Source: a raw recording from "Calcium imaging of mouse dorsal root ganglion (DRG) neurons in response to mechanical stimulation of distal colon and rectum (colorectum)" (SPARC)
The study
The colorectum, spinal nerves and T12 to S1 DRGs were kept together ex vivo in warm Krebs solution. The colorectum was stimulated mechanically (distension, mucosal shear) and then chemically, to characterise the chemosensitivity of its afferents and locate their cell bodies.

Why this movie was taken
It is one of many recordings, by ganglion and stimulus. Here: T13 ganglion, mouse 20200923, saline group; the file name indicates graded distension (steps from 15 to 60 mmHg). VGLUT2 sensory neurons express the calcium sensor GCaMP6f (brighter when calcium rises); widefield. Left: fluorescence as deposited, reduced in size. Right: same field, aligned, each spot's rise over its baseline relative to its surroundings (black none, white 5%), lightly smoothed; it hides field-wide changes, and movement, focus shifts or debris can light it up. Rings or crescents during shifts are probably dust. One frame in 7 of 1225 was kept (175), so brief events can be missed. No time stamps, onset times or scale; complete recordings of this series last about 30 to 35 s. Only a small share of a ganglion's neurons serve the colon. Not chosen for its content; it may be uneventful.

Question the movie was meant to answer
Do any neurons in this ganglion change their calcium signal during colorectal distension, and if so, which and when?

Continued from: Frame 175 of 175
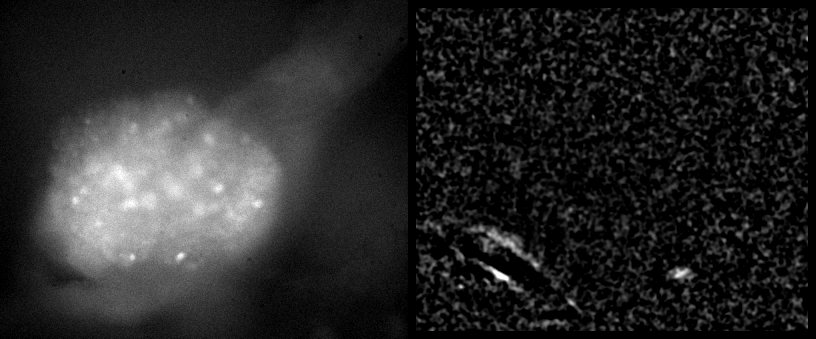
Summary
T13 sensory neurons send one axon branch to the periphery and one to the spinal cord. In the minority serving the colorectum, stretch opens mechanically gated channels; spikes reaching the soma admit calcium, and GCaMP6f brightens. Times assume a 30 to 35 s recording.

Most neurons stayed quiet. An outer-end neuron rose by nearly 3% over frames 11 to 30 (about 2 to 6 s) and by 1.6% near frame 45. A spot near the lower margin held about 2% to frame 52 and lost its last trace when the ganglion shifted at frames 72 to 74. A mid-ganglion neuron rose briefly, by about 1.5%, over frames 92 to 96 (about 16 to 19 s) and 162 to 166 (about 28 to 33 s).

The ganglion shifted in small steps. From frame 111 the whole field, empty bath included, dimmed. At frame 125 (about 21 to 25 s) the light returned as the nerve swung sideways by about a soma's width and jolted the ganglion. The nerve recovered at once; the lower border slipped and recoiled, then stayed displaced from about frame 146.

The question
The movie answers only partly. It shows no sustained response, but one neuron probably fired: the mid-ganglion cell, near frames 93 and 163. Both rises are brief, soma-sized and free of movement, and lie exactly where a neuron responds strongly in another distension recording of this ganglion at a different focus. The outer-end neuron (frames 11 to 30 and near 45) has larger, transient-like rises, but is less secure because the ganglion was drifting. The lower-margin spot and two late, steady spots (from about frames 150 and 155) are weaker and may be focus. The strongest map signals, from frame 125, are displaced tissue. Without pressure timing, no change can be assigned to distension. Deep or masked responses could have been missed.

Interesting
1. The mid-ganglion neuron fired briefly here, yet its counterpart in the companion recording stays active for many seconds. Being out of focus may hide all but its largest transients, or its response may vary between distensions. I am fairly confident that it is the same cell, unsure of its firing. Imaging both focal planes during one pressure-timed distension would test this.

2. The nerve swing and the return of light came in the same step. A disturbance of the bath or light path explains both better than a gut contraction, which could not brighten empty bath. I am confident of the coincidence, moderately of the cause. Recording pressure, bath level and ambient light together, with the gut disconnected as a control, would separate these.

3. The interior somata showed no detectable rise just after the jolt. Sideways movement of the nerve may be too weak to excite these axons, or spikes may not raise somatic calcium visibly here. My confidence is moderate for a lack of large responses, low for true silence. Calibrated nerve displacement with electrical recording, then nerve stimulation as a positive control, would help.

